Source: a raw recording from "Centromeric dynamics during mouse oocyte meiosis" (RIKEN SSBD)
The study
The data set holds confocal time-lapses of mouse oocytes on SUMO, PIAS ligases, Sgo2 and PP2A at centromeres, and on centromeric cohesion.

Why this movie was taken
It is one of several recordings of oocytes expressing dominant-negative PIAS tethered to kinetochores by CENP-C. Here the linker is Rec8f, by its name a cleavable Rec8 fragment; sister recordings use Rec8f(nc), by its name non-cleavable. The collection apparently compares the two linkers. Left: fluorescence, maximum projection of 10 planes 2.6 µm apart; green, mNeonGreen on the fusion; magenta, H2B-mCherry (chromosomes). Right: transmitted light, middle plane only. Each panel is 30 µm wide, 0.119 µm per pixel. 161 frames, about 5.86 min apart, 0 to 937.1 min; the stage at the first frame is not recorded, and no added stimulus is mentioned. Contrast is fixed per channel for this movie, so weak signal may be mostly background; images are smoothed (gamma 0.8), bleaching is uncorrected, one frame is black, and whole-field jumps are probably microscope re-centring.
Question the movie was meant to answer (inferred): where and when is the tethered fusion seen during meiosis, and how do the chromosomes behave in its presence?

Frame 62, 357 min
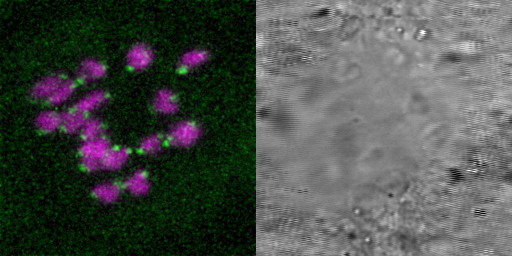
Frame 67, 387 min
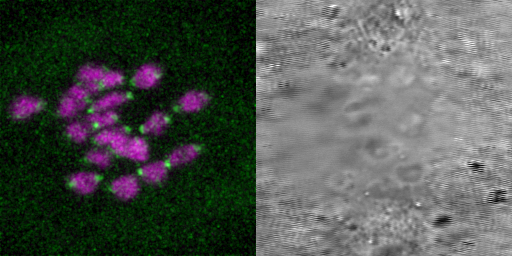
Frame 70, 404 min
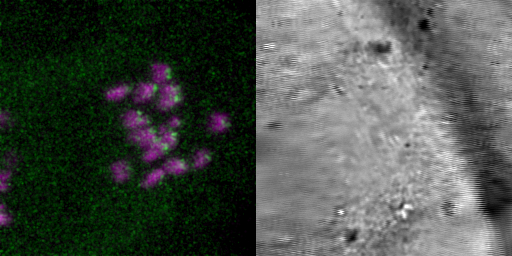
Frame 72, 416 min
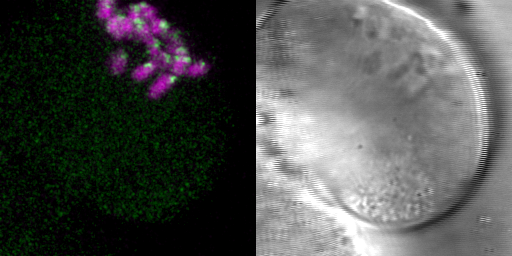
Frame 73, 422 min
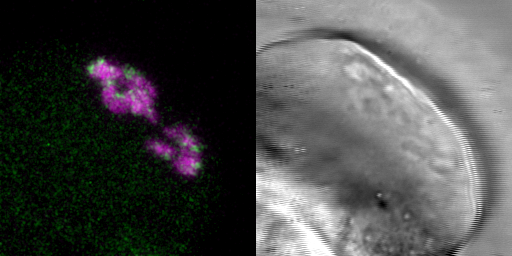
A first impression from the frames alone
Homologues part synchronously although the bivalents never formed a plate. Seen: at 375-387 min most resolvable bivalents share one axis with fusion foci at both ends, but they are spread along that axis, some end to end. By 398 min smaller bodies replace them across the field, and by 404 min two sets are far apart. Known: other mouse oocytes can divide with misaligned bivalents, and separase is held back mainly by unattached kinetochores. Inference: tension at each bivalent may satisfy the checkpoint without congression, so orientation and position are uncoupled here. A checkpoint weakened by PIAS(dn) at kinetochores, or plain oocyte variability, also fits. The notes report compacter arrays in oocytes with the non-cleavable linker, so the PIAS portion alone is not an obvious cause.

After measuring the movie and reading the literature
Homologues separate before bivalents visibly form a plate
In one of six filmed mouse egg cells, the paired chromosomes pointed the same way and then separated within about six minutes while still, in a flattened projection, scattered along the division axis instead of lined up at the middle.

Two decisive tests cannot be run here: 3D position of the bivalents and fusion-free oocytes. The claim is therefore about a projection of one oocyte.

In meiosis I, paired homologues (bivalents) usually gather at the spindle equator before separating. In 1 of 6 oocytes examined, this one, they did not do so visibly. At frames 67-68 the 9-11 bivalents with readable foci at both ends, of an expected 20, were nearly parallel (resultant 0.97-0.98), while at frame 67 their midpoints covered 18 µm along the axis and 12 µm across it. The chromosome mask never became plate-like from frame 20 (smoothed ratio at least 1.08), and the array was still contracting, from 6.7 to 4.2 µm along the axis over the last 13 intervals. Within one 6-min interval smaller bodies replaced the bivalents across the field and two sets moved apart.

Could the projection produce this? Partly. A tilted plate looks spread, and bivalents here are short in projection. The midpoint ratio is uncertain (0.80-1.96), and at frame 68 the spread was about equal in both directions. Against a plate seen nearly end-on are foci 3-5 µm apart and sets about 19 µm apart in projection, unless the spindle rotated in anaphase. Transmitted-light focus shows no gradient along the axis, but that test behaved inconsistently in its controls. I leave tilt about 15% as the whole cause.

The five siblings were tighter along the axis. One non-cleavable oocyte formed a clear plate; L36 kept a few bivalents off the plate; L38 is seen near its pole. The mask ratio alone does not distinguish this oocyte from the compact nc L26. Six oocytes do not support a linker effect.

The cause is untested. Spindle, Mad2, securin and tension are not imaged. Anaphase came about 6 h after nuclear envelope breakdown, at the early end of the six, so a mildly weakened checkpoint, or simply too little time for congression, remains open. Tension is not shown. Ordinary variation, with anaphase insensitive to position, is my best explanation (about 60%).

The idea is in print. The nearest paper I opened states that meiosis I is unaffected by rare misaligned bivalents and that the checkpoint response to a few misaligned chromosomes is weak (PMC3898714). Titles in reference lists, not opened, say that APC timing follows attachment, not alignment or tension. What is left as new is the extent: most of an array, not a few stragglers, in one oocyte. The source paper was not found, so whether it mentions this is unknown.

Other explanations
1. Tilted view of a flat plate (about 15% as the whole cause; partial tilt likely). For: projection without z; short projected bivalents; midpoint-ratio interval includes 0.80; ratio about 0.94-0.97 at frame 68. Against: a round plate needs a nearly end-on spindle to look this spread, when foci would not lie 3-5 µm apart; sets reached about 19 µm apart in projection, as in side-on nc L23 (19.1 µm), unless the spindle rotated during anaphase. Transmitted-light focus showed no gradient along the axis (r=-0.02, n=107 non-independent object-frames; L38 late frames -0.39, L36 -0.32). This test is weak: in earlier L38 frames it gave +0.21 (p=0.10) along and -0.33 across, the L38 axis is poorly defined, and sharpness in L56 varied with distance across the axis (r=0.27).
2. The fusion weakens checkpoint or congression (about 20%). For: L56 anaphase came about 5.8-6.3 h after nuclear envelope breakdown, at the early end (bounds from sampled frames: L23 at least 5.7 h, L38 at least 6.1, L36 at least 6.2, L45 6.8-7.8, nc L26 7.5-8.5); the Rec8f oocytes look looser than nc L23. Against: the nc fusion has the same PIAS part and forms a plate in L23; Rec8f L45 was plate-like earlier (ratio 0.65); no control to define early.
3. Spindle geometry, large central spindle and very large polar body (about 5%): large polar body in L56 and L38; spindle unlabelled.
4. Segmentation, bleaching or stage jump as the cause of separation: rejected; visible by eye at frames 69-70.

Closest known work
PMC3898714 (opened by passages), the nearest opened: states that meiosis I is unaffected by rare misaligned bivalents and that the checkpoint response to a few misaligned chromosomes is weak; also reports univalents and chromatids segregating without prior congression. Same: mouse oocyte anaphase I without a full plate. Different: univalents or chromatids, with APC/C forced or cohesin cut. Left as new: the extent, most of a bivalent array, in one oocyte.
Lane 2012, Gui and Homer 2012, Sebestova 2012 (not opened; titles in reference lists): APC timing predicted by attachment but not alignment or tension; checkpoint uncoupled from position; lack of response to unaligned chromosomes. These are leads, not tests.
PMC12457643 (opened by passages): Kif11-haploinsufficient oocytes, misaligned and poorly stretched bivalents, anaphase delayed or blocked; differs by the delay.
PMC5733479 (opened by passages): review, used for references.
PMC3220673 (abstract only): robust checkpoint, contrary emphasis.
PMC5222697 (abstract only): PIAS needed for congression in worm oocytes.

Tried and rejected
H2B-mask ratio alone as plate test: it is high also in pole-on L38 and compact nc L26. Watershed counts (30 at frame 69) are too merged to score 20:20 segregation. Transmitted-light focus test is weak, with inconsistent controls. Automatic focus detection was too noisy, so pairs were picked by eye from a check. Frame 71 set separation (5.8 µm) discarded because only one set is in the field. My earlier statement that anaphase was not early was withdrawn: L56 is at the early end of the six.

